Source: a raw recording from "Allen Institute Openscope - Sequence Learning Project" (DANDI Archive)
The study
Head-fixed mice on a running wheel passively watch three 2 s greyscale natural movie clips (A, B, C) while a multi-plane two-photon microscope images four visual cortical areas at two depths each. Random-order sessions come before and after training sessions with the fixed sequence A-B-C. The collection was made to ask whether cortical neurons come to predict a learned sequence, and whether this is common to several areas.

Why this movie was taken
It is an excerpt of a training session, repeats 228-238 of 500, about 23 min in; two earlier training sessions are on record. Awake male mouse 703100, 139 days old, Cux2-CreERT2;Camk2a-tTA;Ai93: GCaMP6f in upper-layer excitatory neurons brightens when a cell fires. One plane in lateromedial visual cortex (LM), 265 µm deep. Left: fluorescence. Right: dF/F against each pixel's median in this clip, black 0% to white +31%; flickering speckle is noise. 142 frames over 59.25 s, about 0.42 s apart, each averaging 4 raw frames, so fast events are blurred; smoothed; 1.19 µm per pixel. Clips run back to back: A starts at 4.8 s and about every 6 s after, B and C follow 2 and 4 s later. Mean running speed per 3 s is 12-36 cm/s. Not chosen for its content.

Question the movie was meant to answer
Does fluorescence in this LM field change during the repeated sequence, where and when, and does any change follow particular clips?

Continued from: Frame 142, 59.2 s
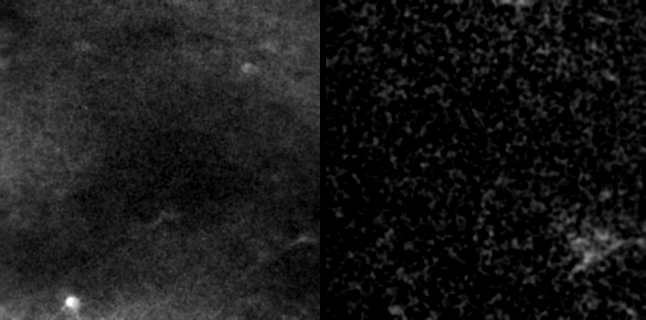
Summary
Upper-layer excitatory neurons in LM combine visual, recurrent and feedback input. Their spikes admit calcium, which brightens GCaMP6f and is then pumped and buffered away. Over 59 s most of this plane stayed near its median while different neurons took turns firing briefly.

An edge neuron burst across a B-to-C change (15.1 s) and took about 2 s to clear most of its calcium. A cell almost invisible at rest burst late in A at 24.4 and 42.4 s. The ringed cell fired hardest early in A (35.3 s), with calcium in dendrite-like processes, and its signal collapsed by 36.1 s. Two cells fired together just before A (46.6 s), and another edge cell was already past the ceiling late in C (52.5 s).

Neuropil rose early in every A clip, by 1 to 8% around the ringed cell, and more weakly in many B clips about 1.2 s in. The largest A rises (5.5, 35.3, 47.5 s) came when the mouse ran slowest. In other mice the sign of running modulation varies among higher visual areas [PMC8967903], so this may be a state effect, but three events are few.

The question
Yes, for some signals. Neuropil peaked within about a second of all nine A onsets in full view, mostly around the ringed cell. Shifting the repeats at random rarely gave as consistent a pattern (about 1 in 2,000). In a random-order session of the same field four days later, that part again rose early in all eight A clips, fell in nearly all grey screens, and rose later, about 1.2 s in, after B. The A rise is therefore probably a sensory response to the clip, not a learned prediction. Neuropil is known to respond to vision more reliably than nearby somata in V1 [PMC5519560].

One soma, about 80 µm from the ringed cell, rose 0.2–0.7 s into C in 9 of 10 passes (strongest at 9.2, 33.2 and 45.4 s), with occasional firing early in B (7.1, 49.2 s). The ringed cell favoured early B (1.3, 7.1, 37.4, 49.2, 55.0 s) but missed several; its A firing (5.5, 35.3 s) was rare. Most other bursts followed no clip. Ten repeats in fixed order cannot show prediction: late-C or late-A firing could be drive by the current clip or anticipation of the next.

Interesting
1. The ringed cell's processes brightened with its soma at 35.3 s, and the long one faded by 35.7 s while the soma was still about 40% above rest. Back-propagating spikes with faster dendritic clearance would fit. Moderately sure, because a small local focus change cannot be excluded. Faster imaging at several depths, with patch recording, would test it.

2. A source adjoining the very bright body lit up late in C or at the C-to-A change in most passes, and late in B in four. The body's core stayed near its median at these times but rose alone at 25.2 s, so these are probably two neurons, or a neuron and another cell's process. In an earlier fixed-order session it again often lit at clip ends, less clearly in the random one. Drive by the final movie frames or anticipation would both fit. Unsure. Volumetric stacks and all 500 repeats compared with random order would separate these.

3. The branching patch at the field edge at 59.2 s (0.4 s into A) overlies patches at 5.5 s (0.7 s into A) and 0.0 s (about 1.2 s into A). It could be a dendritic arbor or axon cluster with recurring local input. Low confidence, given few matches. Averaging all repeats, then comparing random-order sessions, would test it.

